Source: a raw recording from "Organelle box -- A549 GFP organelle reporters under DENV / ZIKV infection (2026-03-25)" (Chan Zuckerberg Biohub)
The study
Live A549 human lung adenocarcinoma cells, each well carrying one GFP-tagged organelle marker (NPM1, H2BC21, ACTB, SLC3A2 or G3BP1), were imaged on a spinning-disk confocal every 6 h in two uninfected wells, one Dengue-infected well and one Zika-infected well.

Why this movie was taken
It is one of 15 uninfected control fields for the ACTB marker (this one in well B3), for comparison with 6 Dengue and 8 Zika fields; it was not chosen for any event. Left: GFP-tagged ACTB (actin cytoskeleton), a maximum projection that may not span the cells' whole depth, gamma 0.7, fixed contrast, brightest parts may saturate. Right: label-free phase of the same field, one plane. 0.353 µm per pixel. Only 4 frames, at 0, 6, 12 and 18 h after the first; cells can move, divide or detach unseen between them. No virus was added here; in infected wells filming began a few hours after virus addition, dose not given. No channel reports infection, and predicted nucleus and membrane channels are not shown. No bleaching, drift or focus correction was added. Fields of one well may overlap.

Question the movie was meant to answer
Without virus, how do cell number, shape, arrangement and the ACTB-GFP signal compare across 18 h?

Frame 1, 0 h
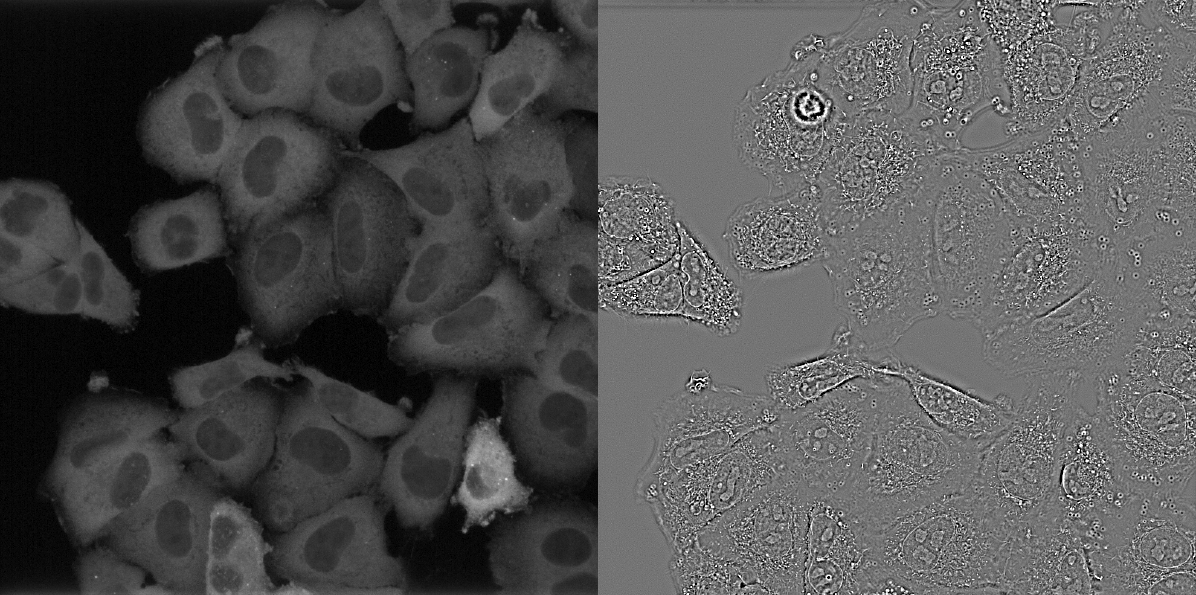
These are A549 cells, a lung adenocarcinoma line that still grows as adherent epithelial islands, and they carry GFP on β-actin. Actin cycles between soluble monomers and filaments. Filaments support the cortex, push out lamellipodia and ruffles, and, with myosin, generate tension against neighbours and substrate. With no virus added, the 18 h series tests what growth, crowding and migration alone do to cell shape and ACTB-GFP, the baseline for the Dengue and Zika wells.

At the start the culture is subconfluent, covering roughly 70% of the field, and looks healthy. Most cells are flat and spread, joined into islands around cell-free gaps, and the phase image shows granular cytoplasm and nuclei with nucleoli. All appear to be in interphase, since none is rounded and nuclei still exclude the reporter. Most nuclei are smooth ovals, but a few are lobed, notably in the left-hand island, and a large, dim cell in the lower-right corner appears to hold two. ACTB-GFP is mostly diffuse in the cytoplasm and dimmer in nuclei, as expected from known active export of actin by exportin-6 (PMC6694222). Few stress fibres are resolved, so much of the tagged actin is probably monomeric or in fine meshwork. Small ruffles and spikes mark some free edges, and two slender cells line the central gap, touching at their tips. One compact, spiky cell is far brighter than its neighbours; it may express more fusion protein, or be contracted and thicker.

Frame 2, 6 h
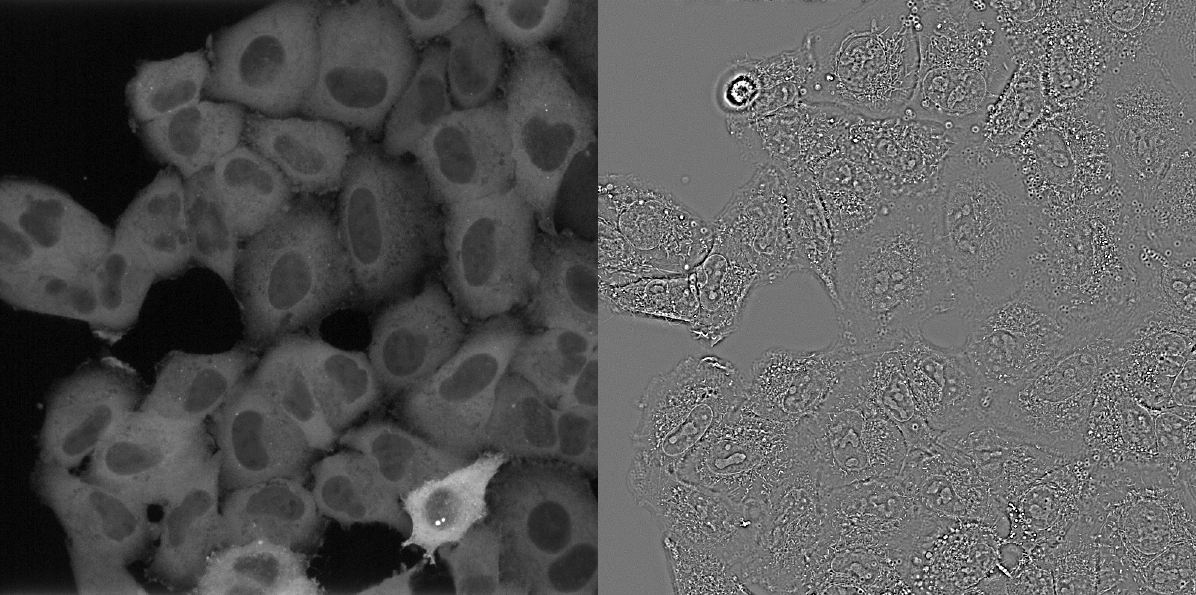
The epithelium is filling its free space, by cell migration and probably by division. The small left-hand island has joined the main sheet through a bridge of cells, and the central gap has narrowed, leaving a small oval hole beside a larger opening. The slender shapes along that gap have given way to broader cells, probably through Arp2/3-driven protrusion and spreading.

More nuclei are in the field. Where two large cells lay at the upper-left edge there are now several smaller ones, and the once-isolated cell's place is taken by two neighbours. Unseen mitoses would explain this, though cells could also have moved in.

ACTB-GFP stays mostly diffuse and nucleus-excluded, with no broad rise in stress fibres, so the sheet reorganises without an obvious change in overall actin distribution. The brightest cell, probably the same one, is longer and more spread yet still bright, favouring higher expression over contraction. Two intense puncta overlying its nucleus may be actin aggregates.

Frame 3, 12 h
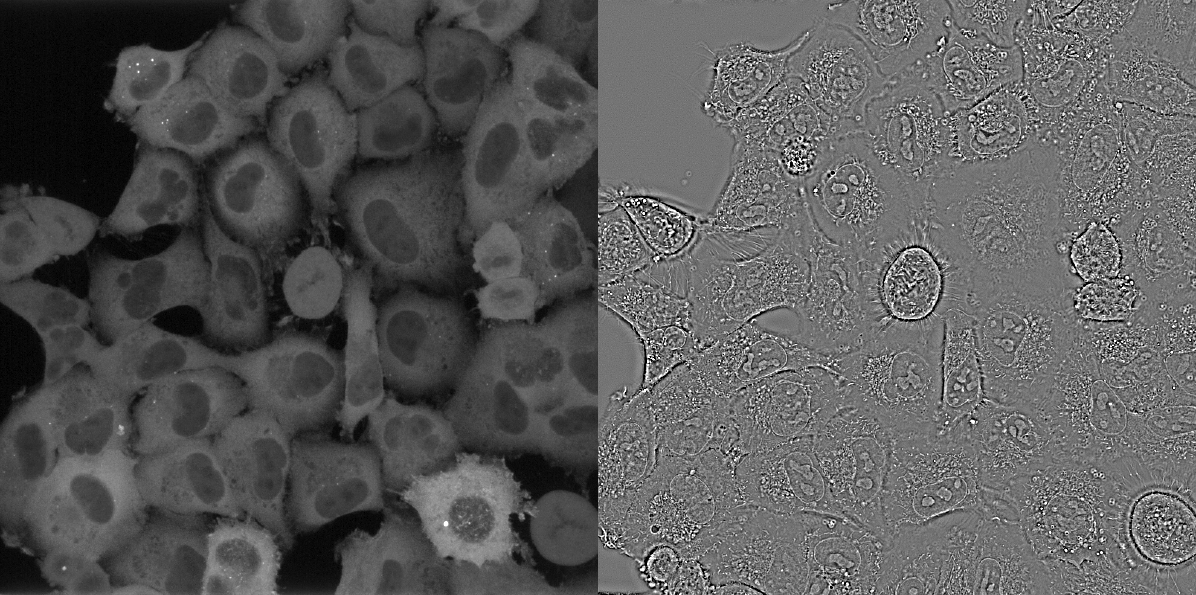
Division is now directly visible, supporting the earlier guess that growth helps fill the field, and one mitosis looks abnormal. Two cells have rounded up, one at the sheet's centre and one at the lower-right edge. Their ACTB-GFP is nearly even with no nuclear exclusion, as expected once the envelope breaks down, except where chromosomes probably exclude actin. In the central cell that zone is a single bar, a probable bipolar metaphase plate. In the larger lower-right cell it has three arms meeting at a point, probably a tripolar metaphase. This cell occupies the site of the large, dim, apparently binucleate cell, a plausible parent: tetraploid cells carry extra centrosomes and can form multipolar spindles (PMC3208627).

In mitosis, RhoA-driven cortical actomyosin and osmotic pressure round the cell (PMC3763371); fine fibres radiating from both are probably retraction fibres that keep adhesion sites for respreading, and rounding has exposed substrate around both. Two compact neighbours toward the right hold narrow, dim nuclei parallel to their shared border, as in late telophase or just after, so they are probably new daughters.

On the left, cells bridge the large opening, leaving a small hole. Beside it, however, a new hole of about 430 µm² has opened where cells were continuous at 6 h. Fine, straight fibres across it suggest that edges there pulled back under tension. The brightest cell has spread further yet stays bright, again favouring high expression. Several flat, attached cells have lobed nuclei, one with a micronucleus-like body, so such shapes cannot by themselves indicate infection.

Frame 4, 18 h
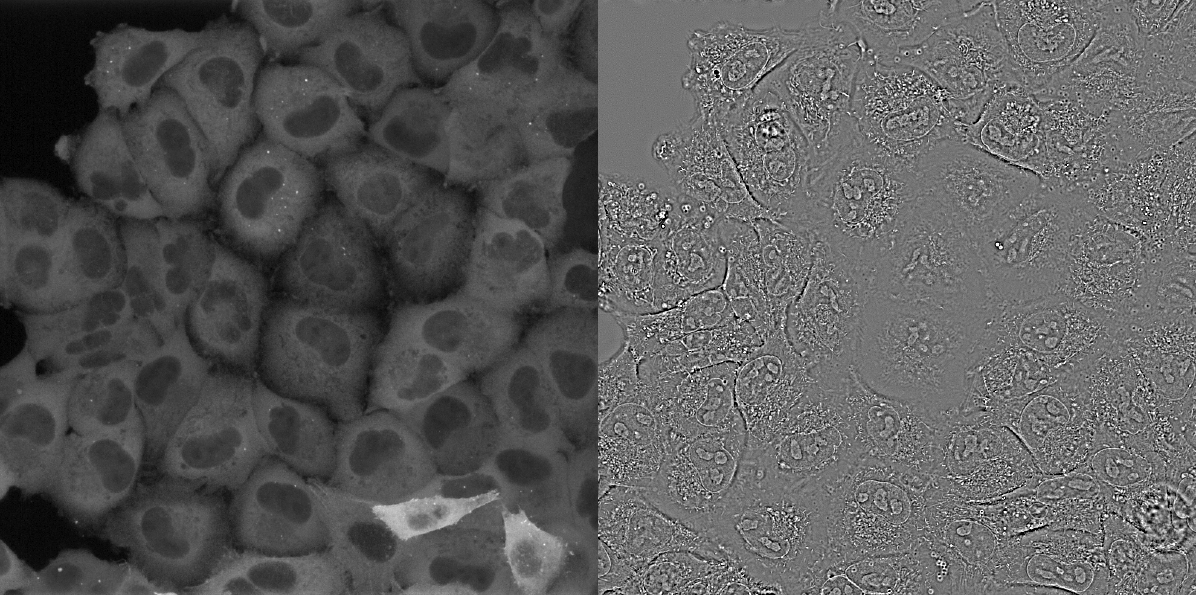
The epithelium has closed its interior holes: cells beside the two left-hand gaps have spread into contact, including across the hole new at 12 h, so that retraction was temporary. Two flat cells with interphase nuclei lie side by side where the metaphase cell stood. They are probably its daughters, respread as mitotic cortical tension relaxed and adhesions re-formed, though division itself fell between frames. No compact cells remain at the right-hand pair's site, so those daughters have probably flattened too. The fate of the probable tripolar cell is unclear: phase shows a mottled, out-of-focus body at its site with no rounded ACTB-GFP counterpart, which could be a dying or detached cell or unrelated debris.

Two smaller, elongated bright cells now lie near the brightest cell's former position. It probably divided, passing on high expression, since their combined area is close to its own; the lower-edge bright cell would have had to move about 100 µm to be one of them, so migration is less likely, though cells could also have entered from outside the field.

Closure is not uniform. At the lower left, cells that were in contact at 12 h have separated, opening about 610 µm² of substrate, while the smaller edge gap there has been covered, so migration and tension are still redistributing the sheet. Lobed and horseshoe nuclei persist in attached cells without virus. ACTB-GFP stays mostly diffuse and nucleus-excluded: over 18 h, this control becomes more crowded and cohesive without broad actin reorganisation.

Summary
A549 cells grow as adherent epithelial islands, and actin does their mechanical work: protrusion at free edges, tension against neighbours, and cortical rounding in mitosis. At 0 h the culture was subconfluent, with flat interphase cells around open gaps. By 6 h the left-hand island had joined the main sheet and more nuclei were present. At 12 h two rounded cells, one with a probable bipolar metaphase plate and one with a three-armed, probably tripolar figure, showed directly that the culture was proliferating. Fine fibres around them were probably retraction fibres, and a compact pair with parallel, narrow nuclei was probably in or just past late telophase. Filling was not one-way: a hole opened in the left-hand bridge by 12 h and closed again by 18 h, when cells at the lower left separated. By 18 h two flat cells, probably daughters, filled the central mitotic site and the interior holes had essentially closed, although no division was followed from start to finish. Growth, migration and respreading probably all contributed. ACTB-GFP stayed mostly diffuse and nucleus-excluded in interphase cells throughout.

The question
The movie answers it partly. Cells cover about 72, 81, 87 and 93% of the field at 0, 6, 12 and 18 h. By eye, visible nuclei rise from roughly 37 through 44 and 50 to about 55, though overlap, lobing and cells crossing the field edge make this approximate. Because cover grows with number, most new cells fill free space, and the covered area per nucleus falls only modestly. Separate islands become a nearly continuous sheet, while most cells stay flat; the two fully rounded cells at 12 h are mitotic. ACTB-GFP shows no broad change in distribution. Its typical level is about a fifth higher at 6 h and then nearly flat, little more than the frame-to-frame changes in control fields of well A3, so this is not clear evidence of regulation. Exceptions are a few bright cells and the mitotic ones. The 6 h interval hides divisions, migration and losses, so it gives no division rates. One field shows neither well-to-well variation nor any virus effect.

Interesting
1. Rare cells are far brighter in ACTB-GFP. One probably stays bright from 0 to 12 h despite more than doubling its area, with intense puncta at 6 and 12 h; two bright cells lie nearby at 18 h. Inherited high expression is plausible (moderate confidence), and bright cells also lie in clusters in two A3 control fields; puncta as aggregates are less certain. Test by lineage tracking, GFP sorting and phalloidin staining.

2. An uninfected cell makes a probable tripolar metaphase at 12 h where a large, apparently binucleate cell lay at 0 and 6 h (moderate confidence; its parentage and outcome were not seen). Extra centrosomes after failed cytokinesis would explain it. Lobed and horseshoe nuclei, and micronucleus-like bodies, also occur without virus; chromosome missegregation is one possible cause, crowding another. Test with DNA, centrosome and lamin labels, following mitoses every few minutes.

3. Some central cells have dim margins and smooth, granule-poor phase texture, notably at 18 h, with similar cells at 0 h. They may be unusually thin, widely spread cells, some perhaps post-mitotic (low to moderate confidence); limited projection depth could exaggerate the dimness. Test with full z-stacks, a volume dye and lineage tracking.

